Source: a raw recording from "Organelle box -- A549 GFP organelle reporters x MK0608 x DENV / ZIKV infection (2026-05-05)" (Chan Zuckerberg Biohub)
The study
Live A549 human lung adenocarcinoma cells carrying a GFP organelle marker and an mCherry virus reporter are imaged with or without dengue or Zika virus, and with the replication inhibitor MK-0608 or its solvent DMSO.

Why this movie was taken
It is one of many fields, not chosen for its content. This field is from well F4: Zika virus plus DMSO, no inhibitor. With this marker there are also uninfected wells with DMSO (F2) or 30 uM MK-0608 (F3), 16 fields per well; fields of one well may overlap. Top left: GFP-TOMM20, mitochondrial outer membrane (maximum projection, perhaps not the full cell depth). Top right: label-free phase, one plane. Bottom left: mCherry pAL17, a ZIKV translocation sensor; from general knowledge, not the record, such sensors are anchored in the endoplasmic reticulum and designed to enter the nucleus when cut by the viral protease. Bottom right: merge, GFP green, mCherry magenta. Spinning-disk confocal, 0.353 µm per pixel. Four frames, at 0, 6, 12 and 18 h after the first; filming began a few hours after virus was added, dose not given. Cells can move, divide or detach unseen between frames. Contrast is fixed, gamma 0.7, bright parts can saturate; bleaching, drift and focus are uncorrected.

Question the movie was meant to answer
Do the sensor's location, the mitochondria and the cells' appearance change over 18 h in the virus-treated well, and if so, in which cells and when?

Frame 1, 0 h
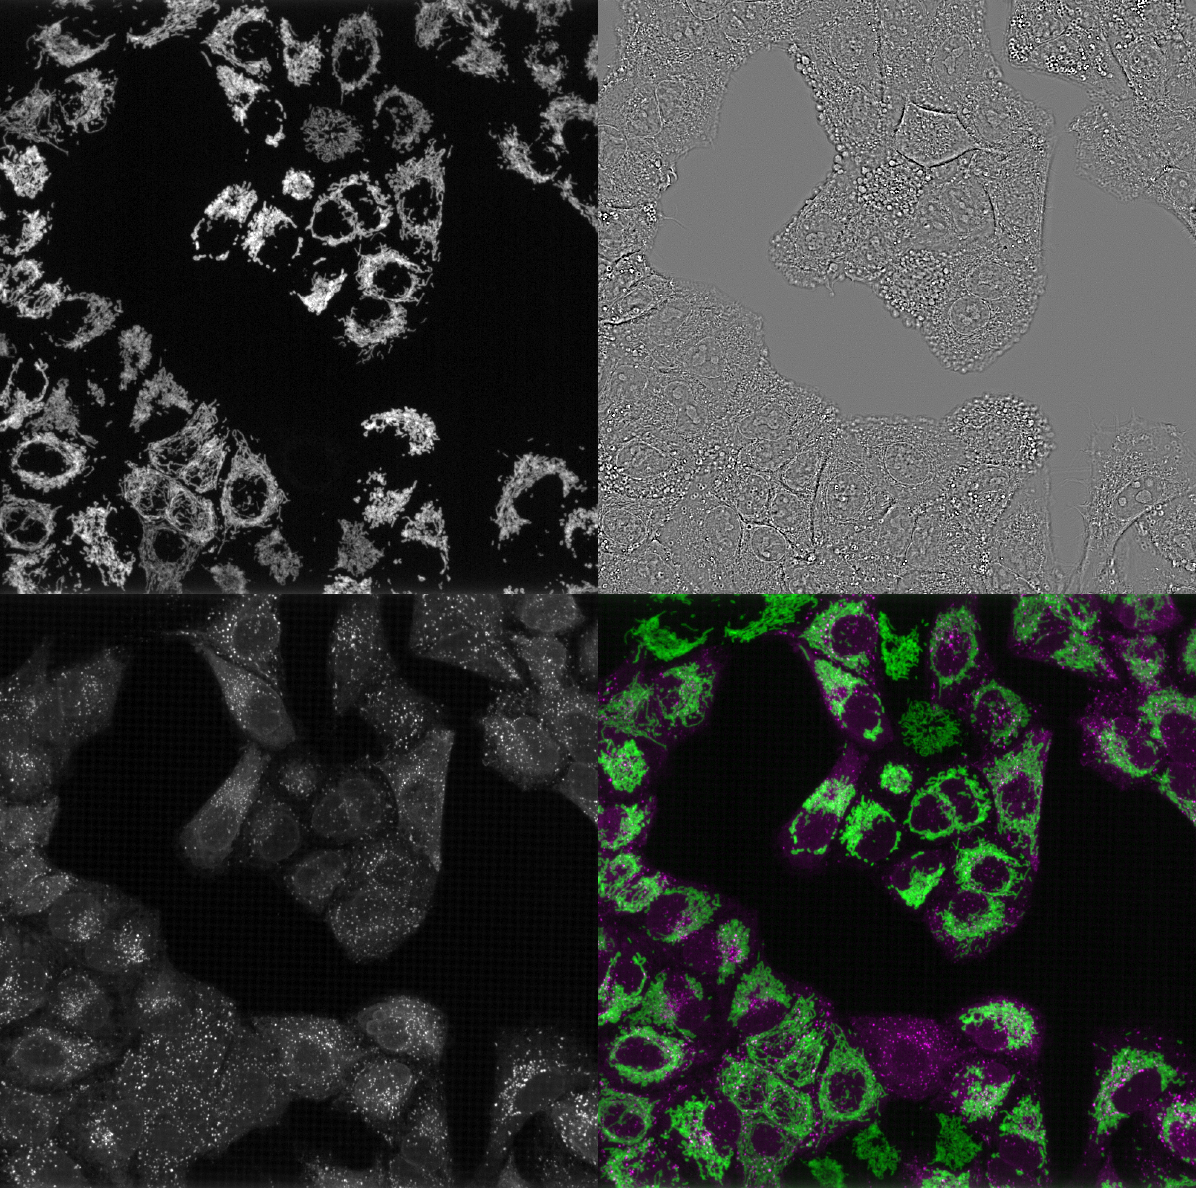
These A549 lung epithelial cells are the hosts, and Zika virus has been with them for a few hours. After entry, the viral RNA is translated at the endoplasmic reticulum into one polyprotein, which the viral NS2B-3 protease helps cut. The sensor exploits that step: intact, it should stay tethered to the ER; once cut, its mCherry should move into the nucleus, marking cells that make active protease. GFP-TOMM20 outlines the mitochondria, whose networks balance fusion and fission and could shift under infection or stress.

The population still looks largely pre-cleavage. The sensor lies mainly in the cytoplasm, as a haze plus bright puncta, and no nucleus clearly outshines its surroundings. The puncta are probably sensor gathered in lysosomes or aggregates, not a sign of infection. Most cells are flat and joined in islands with open edges. Mitochondria form perinuclear tubular networks in many cells, but shorter, clumped ones in others, and one sensor-positive cell has almost no GFP-TOMM20, so expression varies. Some cells in the central island are packed with phase-dense granules or vesicles. With this variety already present at the start, neither granularity nor short mitochondria can by itself identify infected cells; each cell must be judged against its own later state.

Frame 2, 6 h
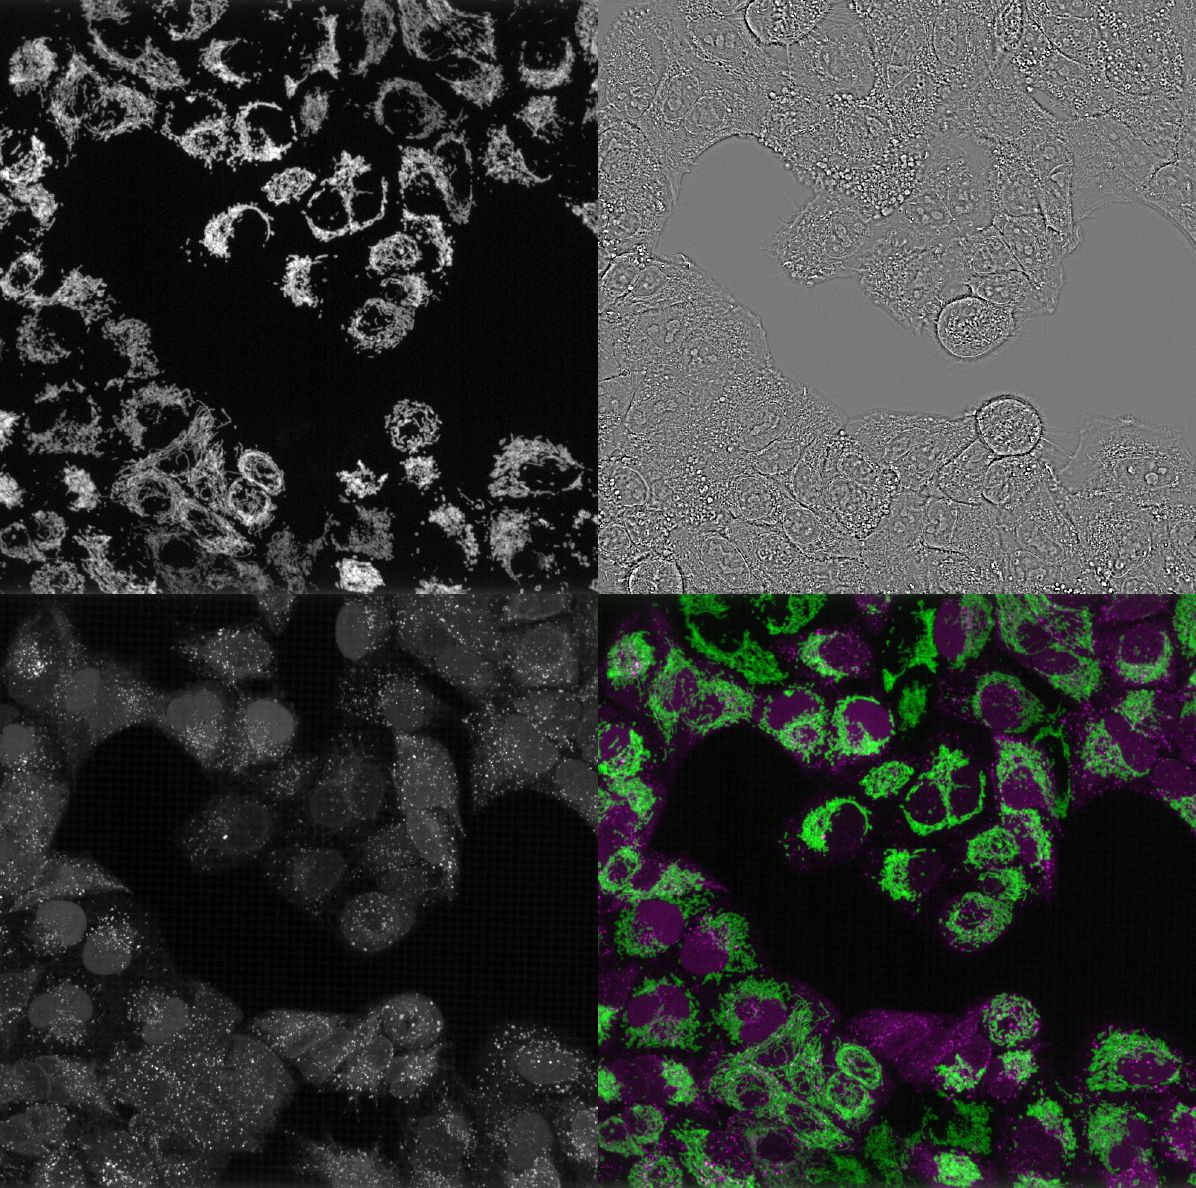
Zika protease now appears to be active in a subset of cells. Roughly ten nuclei, which none did at 0 h, fill smoothly with mCherry above their own cytoplasm, mostly in the left-hand sheet and the cells above the central gap. This fits sensor being cut from its ER anchor and imported, so in these cells viral RNA has probably been translated. Their neighbours, including most of the central island, keep dim nuclei, as expected if cells were infected at different times or not at all. Puncta persist in both groups, so they remain a poor infection marker.

Several nucleus-positive cells have short, scattered mitochondria, while a nearby cluster without clear nuclear sensor keeps long tubules. But positive cells above retain tubules, and short forms predate this signal, so a viral cause is unproven.

Two edge cells have rounded up with intact, peripheral mitochondria, probably for mitosis rather than death. Cells also spread and shifted, narrowing the gaps, so not every cell can be traced back.

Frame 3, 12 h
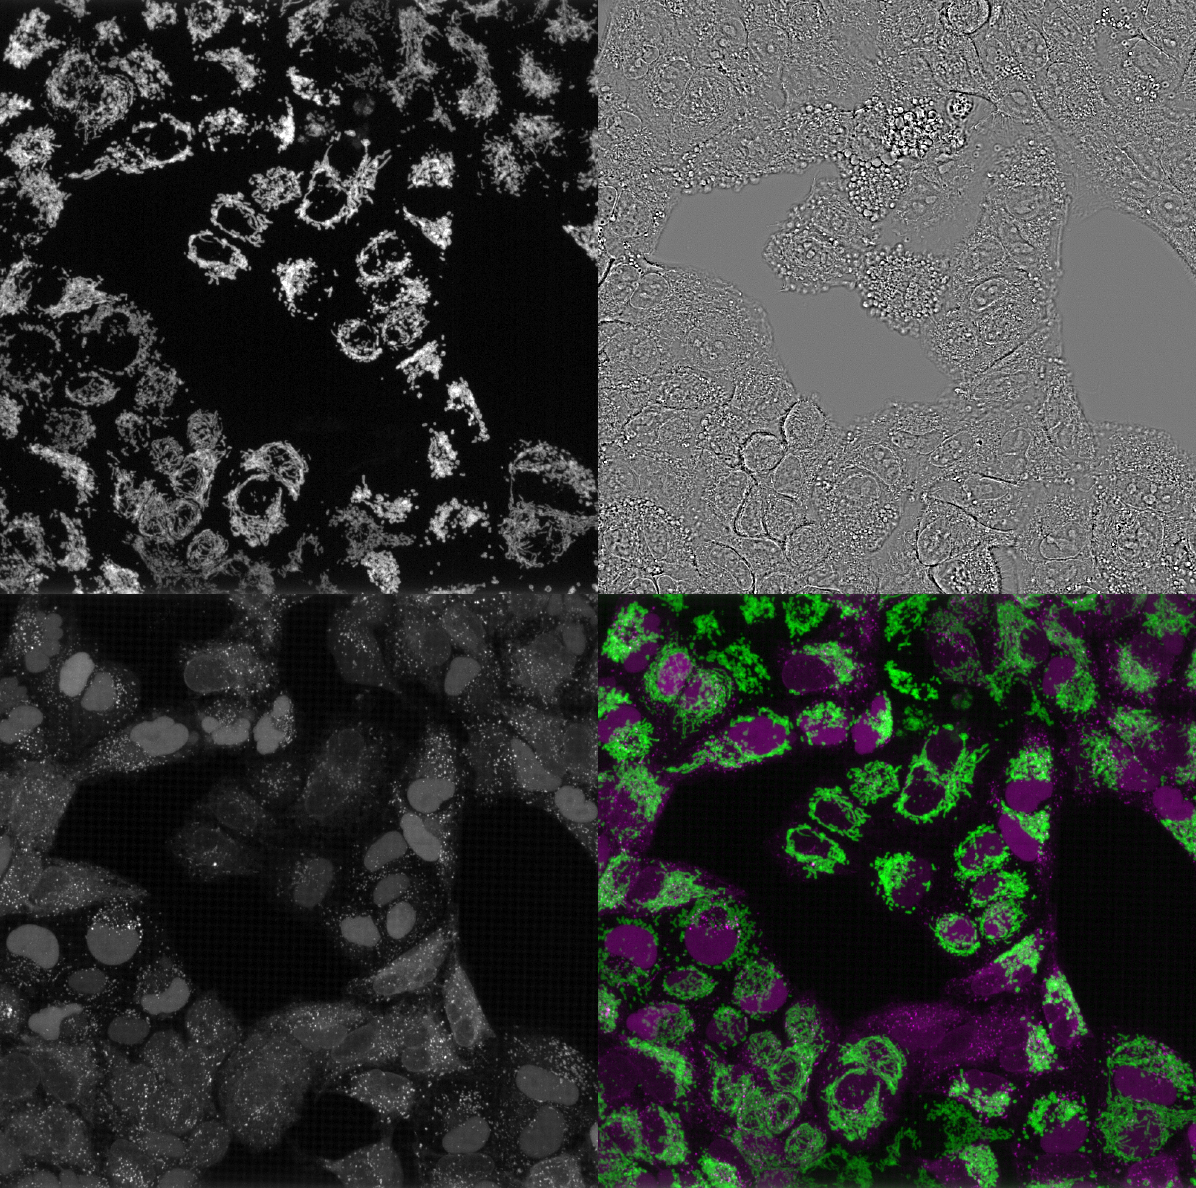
Zika protease activity has spread through much of the population: about 25 to 30 nuclei now hold smooth mCherry well above their own cytoplasm, against about ten weaker ones at 6 h. The right flank of the central island has converted almost as a group, probably from staggered first infections, since new virus may have had little time to spread. The granule-packed cell low in the island has converted too, its nucleus roughly four times its sparse cytoplasm, so low sensor alone need not hide cleavage; the other left-flank nuclei stay dim. Several positive nuclei are indented or lobed, perhaps pressed by replication membranes, which in A549 cells can gather on one side of the nucleus [PMC13288479], though dividing or crowded cells can look similar.

The rounded island cell has given way to two small, neighbouring nuclei, both positive, supporting mitosis. At the island's upper edge, a refractile, vesicle-packed cluster with only faint, blurred GFP-TOMM20 is probably a dying cell; it has too little sensor to show whether it was infected.

Mitochondria are short in many positive cells. In the sensor-dim lower cluster the cells have drawn in, with bright rounded borders, and two small ones hold shorter mitochondria, but most still carry tubules around dim nuclei. That looks like crowding or recent division rather than fragmentation.

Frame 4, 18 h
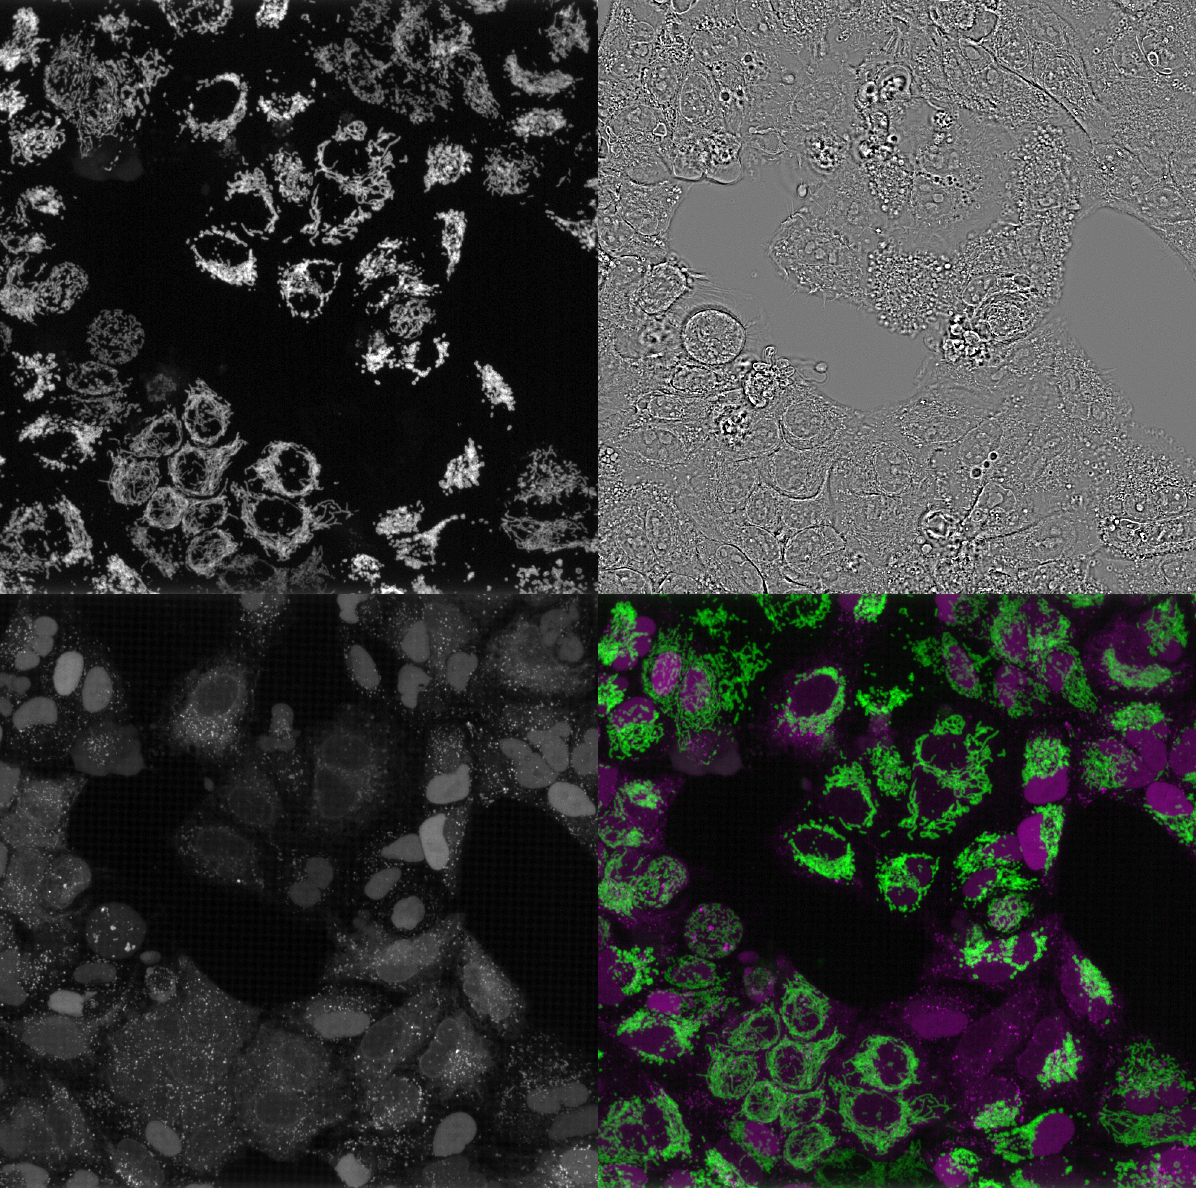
Zika-positive cells now appear to be lost as well as gained. New positive nuclei appear toward the upper right and below the gap, but the total stays near 30. Above the gap, three lobed positive nuclei have given way to one small lobed remnant and a flat body with diffuse GFP and mCherry, beside refractile debris. In the left-hand sheet a crescent-shaped positive nucleus is replaced by a shrunken remnant with blurred GFP-TOMM20. On the island's right flank, where most nuclei stay positive, one of the two small paired nuclei has gone and new debris lies beside its sister. Several infected cells have therefore probably died.

One large left-sheet nucleus was probably not lost this way. Where it lay, a smooth sphere about 21 µm across holds dispersed mitochondria, clumped puncta and even mCherry at about a third of that nucleus's level. The cell has probably rounded and its nuclear envelope opened, letting cleaved sensor mix through the cytoplasm, as in mitosis; early death is possible.

The sensor-dim lower cluster again shows long tubules, now in more, smaller cells than at the start, so it has probably kept dividing. Short mitochondria are common in positive cells, but positive upper-left cells keep long networks. Uninfected fields show few if any filled nuclei and little such debris at this time, which ties both to the virus well without proving how cells died.

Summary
Zika virus makes its proteins at the ER as one polyprotein, partly cut by NS2B-3 protease. The sensor should release mCherry into the nucleus when that protease is active, as a similar ER-anchored reporter does on cleavage by Zika protease [PMC9640912], while GFP-TOMM20 reports mitochondrial shape. At 0 h the sensor lay mostly in cytoplasmic haze and puncta, and no nucleus clearly stood out. By 6 h about ten nuclei had filled weakly, mainly in the left-hand sheet and above the gap. By 12 h 25 to 30 were strongly filled, including the central island's right flank. This staggering probably reflects different times of entry or replication. At 18 h the total stayed near 30: new positive nuclei appeared while others gave way to shrunken remnants and debris, probably through death. Division continued: a rounded island cell gave way to two positive nuclei by 12 h, one of which was gone by 18 h, and the sensor-dim lower cluster grew. Mitochondria varied throughout, with short and long forms in positive cells.

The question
The sensor's location changes clearly. Nuclear filling is absent at 0 h, begins in a subset by 6 h, is widespread by 12 h and is sustained at 18 h. A second field of this well follows the same course, whereas uninfected fields, with DMSO or MK-0608, keep few if any filled nuclei, so relocation goes with the virus rather than with time or division. Because the MK-0608 wells are uninfected, they cannot show whether it needs replication. The lower cluster and most of the island's left flank stay without clear nuclear signal. Mitochondrial change is not resolved: short forms predate the signal, some positive cells keep networks, and measured lengths fall in the virus well by amounts that depend on how mitochondria are outlined. Appearance changes include rounding at 6 h, a probable dying cluster at 12 h, and more debris and lost positive nuclei at 18 h. Such debris is sparse in uninfected fields, so infection probably contributes to death. Six-hour gaps break tracking of single cells.

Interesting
1. The lower cluster lacks clear nuclear sensor through 18 h despite positive neighbours, keeps mostly long mitochondria and probably goes on dividing. It could be a less permissive clone, an interferon-protected patch or simply uninfected. The pattern is fairly sure, the cause unknown. Staining for viral envelope protein or dsRNA and an interferon-response protein, with JAK inhibition, would separate these.

2. Several positive nuclei are indented or lobed at 12 and 18 h, and many are in a second field of this well, while most uninfected nuclei look oval. Replication membranes, which in A549 cells can gather on one side of the nucleus [PMC13288479], might press on them, but one dim cell here was lobed at 0 h, and abnormal division could do the same. Confidence is good for the shape, low for the cause. Lamin and NS3 or dsRNA staining would test it.

3. A sphere at 18 h holds even mCherry where a large positive nucleus lay at 12 h, so a cell with active protease may have entered mitosis and lost its nuclear signal by envelope breakdown. A count of filled nuclei would then miss infected dividing cells. Identity is probable, mitosis against early death uncertain. Ten-minute imaging with a DNA dye and a cleavage-resistant sensor would distinguish these.

